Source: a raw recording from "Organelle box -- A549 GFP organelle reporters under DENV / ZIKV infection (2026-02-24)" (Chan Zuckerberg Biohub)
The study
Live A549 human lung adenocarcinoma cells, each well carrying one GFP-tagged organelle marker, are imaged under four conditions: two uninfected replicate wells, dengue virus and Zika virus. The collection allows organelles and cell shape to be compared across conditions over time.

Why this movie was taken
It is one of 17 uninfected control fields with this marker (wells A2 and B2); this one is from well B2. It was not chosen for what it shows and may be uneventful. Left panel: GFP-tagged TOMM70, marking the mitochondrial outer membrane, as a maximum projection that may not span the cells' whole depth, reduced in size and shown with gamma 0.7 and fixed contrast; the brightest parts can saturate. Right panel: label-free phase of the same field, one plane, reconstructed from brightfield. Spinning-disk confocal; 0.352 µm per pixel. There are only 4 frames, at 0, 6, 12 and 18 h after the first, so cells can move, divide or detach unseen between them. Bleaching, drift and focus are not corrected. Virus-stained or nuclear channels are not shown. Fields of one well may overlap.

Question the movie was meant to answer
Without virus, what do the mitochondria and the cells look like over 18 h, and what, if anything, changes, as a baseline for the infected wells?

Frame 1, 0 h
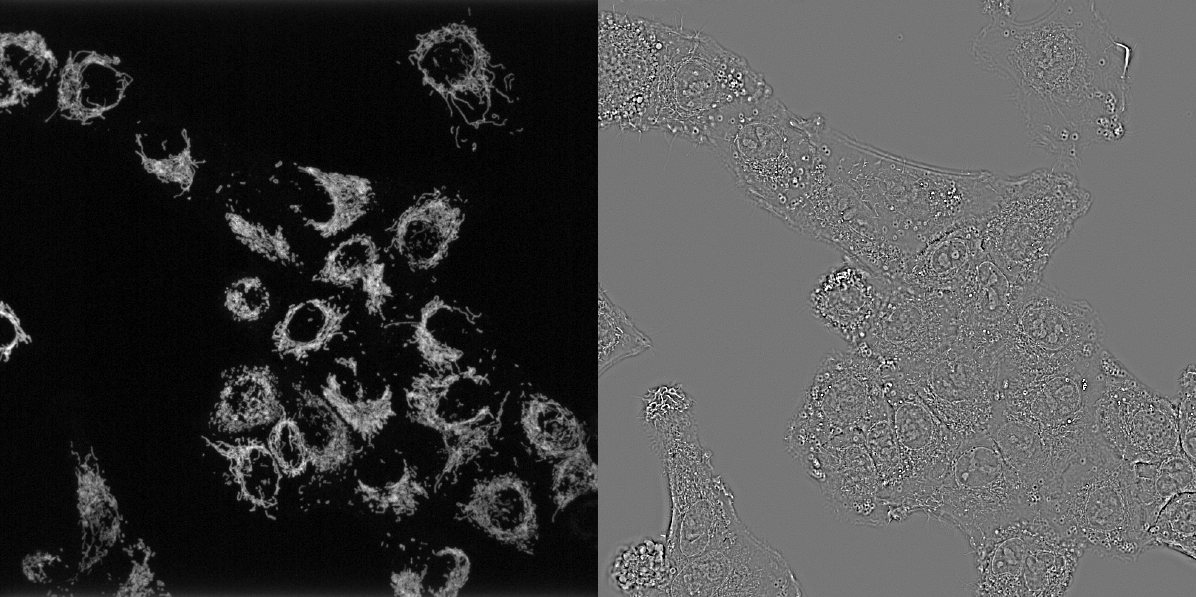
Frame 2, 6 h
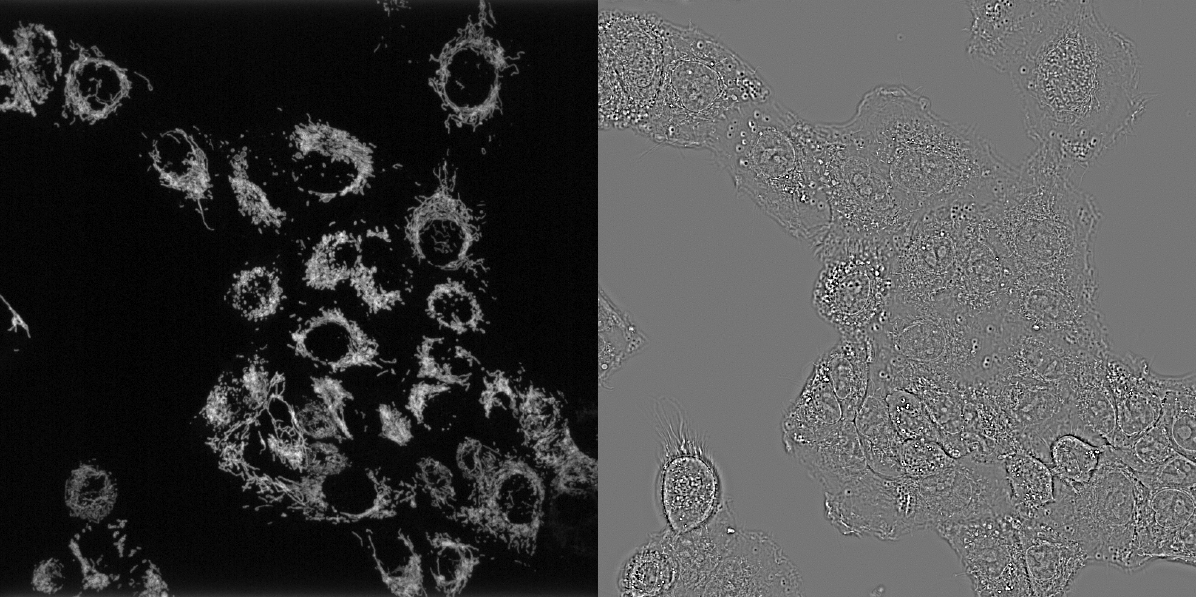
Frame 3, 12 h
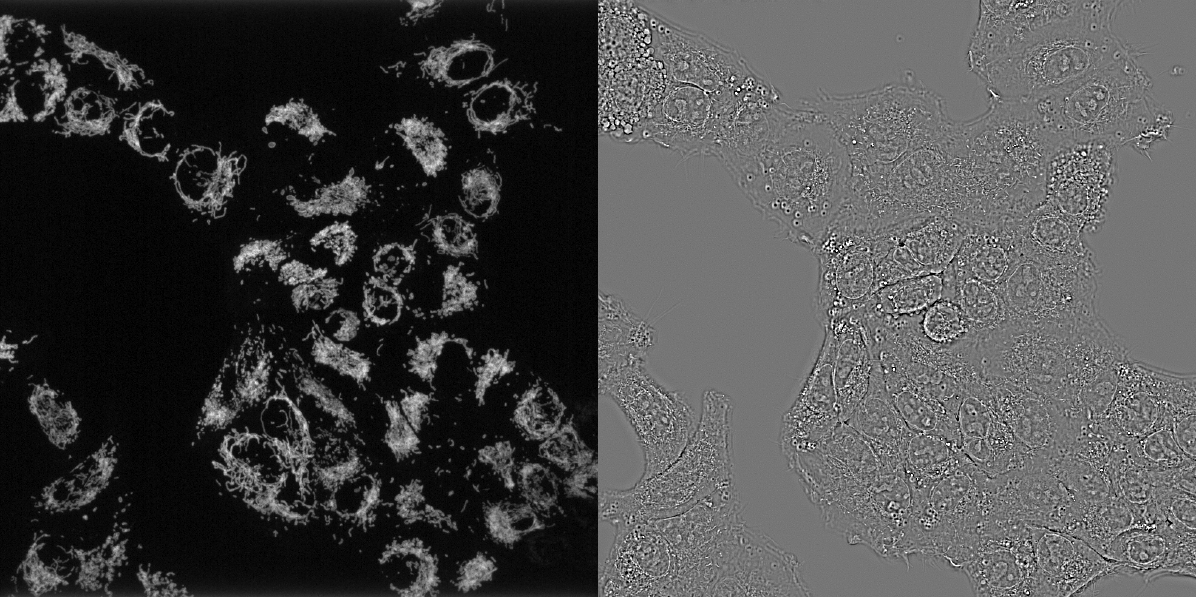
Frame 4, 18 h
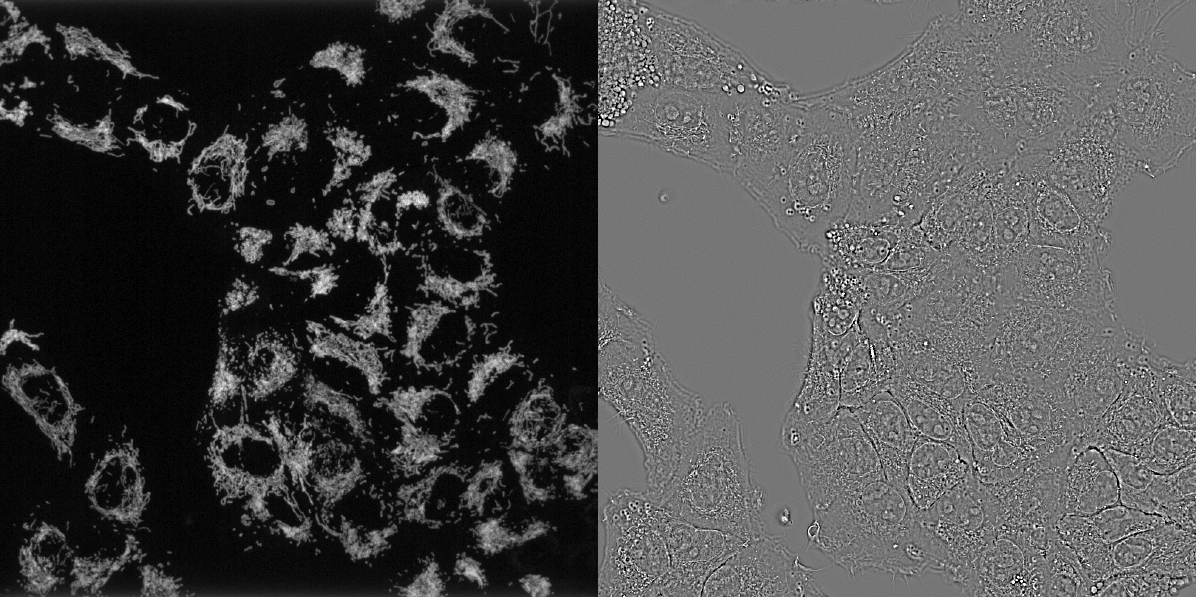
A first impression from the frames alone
A few isolated mitochondria look like hollow, enlarged ovals. In the close-ups, a few detached oval mitochondria at 12 and 18 h have a TOMM70 rim and a darker centre, and look wider than nearby tubules. One ringed cell at 12 h has a similar rounded body within its nuclear area. An outer-membrane marker gives a rim when the matrix is swollen wide enough to resolve, or when a tubule closes into a doughnut. Either would be a focal change in lone peripheral mitochondria while the main network looks normal. It would matter as a baseline, because swollen or ring mitochondria could be taken for viral damage. The notes do not mention them. Sharpening or end-on views of short tubules could mimic the hollow centre.

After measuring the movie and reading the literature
A few enlarged oval mitochondria in uninfected lung-cancer cells
Four lone mitochondria in uninfected lung-cancer cells look like closed ovals about twice the usual width, most likely a swollen form already published for this cell line, so such ovals alone should not be read as virus damage.

Swelling itself cannot be tested here: there is no matrix or membrane-potential marker and no z-slices. What can be seen is that, at 12 and 18 h in this uninfected field, 8 of 645 isolated mitochondria are unusually wide ovals, and 4 of the 8 have a clearly brighter rim. The 4 are 1.7-2.2 µm wide, against a median of 0.88 µm. Their centres are dimmer than their rims but far from empty. The body in the ringed cell at 12 h is wide but has no clear rim. Saturation and a dark sharpening halo are ruled out as causes.

The maximum projection limits what shape can be read. I planted simulated objects into the movie and measured them in the same way. With a blur that reproduces real tubule width, closed shells look like these ovals, while doughnuts and side-by-side tubules never passed (0 of 27 each) and filled bodies had no rim. Cups or indented spheres looked the same as shells. So the 4 ovals are closed or cupped bodies, and the doughnut is the weaker of the reader's two alternatives. Real open rings occur separately, at least one in each of the six movies.

Some evidence goes the other way. No object in five other movies (0 of 6,044) is both as wide and as clearly rimmed; the looser wide ovals occur in 4 of 5, including both virus fields. Half of the wide ovals here lack a clear rim. And 2 of the 4 clear ovals overlie refractile spots in phase, which keeps a droplet or granule in play, although the spots are smaller than the ovals and the other 2 lack them.

The ovals lie mostly in one patch of the island, beyond chance after allowing for position (p = 0.012 and 0.005), but the window size was chosen after looking, and cells were not tracked. This may simply be where lone mitochondria are easiest to see.

The nearest paper I opened, PMC7993880, reports bloated oval mitochondria in untreated A549 cells, outlined by an outer-membrane marker and lasting hours. Cell line, culture state, shape and size match. I take the 4 clear ovals as these 'mito-bulbs', at about 70%; that identity is inferred. The cause is untested; the paper links incidence to time in culture and nutrients.

Nothing here adds to that paper except the possible clustering. The practical use is a caution: wide ovals and open rings occur without virus in this cell line, so neither alone should be scored as viral damage. Infected and uninfected rates were not compared. Raw z-stacks of all fields with a matrix marker would decide the shape and the rate.

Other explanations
1. Indented or cup-shaped mitochondrion: about 14%. Not distinguishable here: 9 of 9 simulated cups pass at 0.6 µm blur, ratio 0.66-0.83. Such shapes are known after uncoupling (PMC5762872). Needs z-slices.
2. Open doughnut: about 2% for the 4 ovals (0 of 27 simulated tori pass). Open rings exist as a separate class.
3. Refractile body or lipid droplet beside or wrapped by a mitochondrion: about 7%. For: phase texture is in the top 1% locally at 2 of 4 clear ovals, (265,130) and (272,145), against 0.4-1.4% of ordinary isolated mitochondria. Against: the other two are at the 62nd-63rd and 10th percentiles, the bright spots are smaller than the ovals and off centre, and a similar spot nearby at (255,142) has no TOMM70. One phase plane, panel alignment uncertain by up to 3 pixels.
4. TOMM70-rich compartment without matrix, perhaps promoted by the tag: about 4%. Peak brightness (0.28-0.30) is at or just above the 90th percentile of ordinary mitochondria, 0.28, so no strong enrichment. Untested without a matrix marker.
5. Overlap, end-on tubules or another projection effect: about 3% for the 4. Side-by-side tubules gave 0 of 27; stacked or coiled tubules were not simulated. More likely for the 1.5-1.6 µm objects.

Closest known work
PMC7993880 (opened, selected passages), 'A549 cells contain enlarged mitochondria with independently functional clustered mtDNA nucleoids'. Same: cell line, no virus or drug, bloated ovals approaching 3-5 µm with outer-membrane Tom20, beside normal tubules, lasting over 4 h; incidence rises with time after seeding and with glucose and glutamine. Its Fig 1 caption suggests it shows this. Differs: Tom20 antibody and matrix EGFP rather than TOMM70-GFP; superresolution, electron microscopy, mtDNA and potential measured. What is left as new: only possible clustering of ovals in a patch of cells; I saw no statement on that in the passages read.
PMC5762872 (opened, selected passages): uncoupling makes indented spheroids that look like rings; drug-induced, but the same imaging caution.
PMC10638388 (not opened, abstract): mito-bulb-like structures in drug-treated oral cancer cells.
PMC10336010 (not opened, abstract): hypoxia-induced megamitochondria; hypoxia is not known to apply here.

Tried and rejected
My first statement that phase shows no consistent droplet is withdrawn as too strong: 2 of 4 clear ovals have a refractile spot. My first model used an assumed blur; at 0.3 µm its shell ratio, 0.55-0.67, did not fit the data. It is replaced by a check, in which blur is compared with real tubules; there too shells at 0.3 µm blur pass 0 of 9. A plateau detector for dense networks gave 11-44 hits per frame, mostly bundles in the gallery shown, and is not used. Simple width cut-offs include clumps. No virus comparison was attempted: one field per virus, 2-3 loose ovals each. A time trend was not claimed, since isolated objects also rise from 218 to 367.

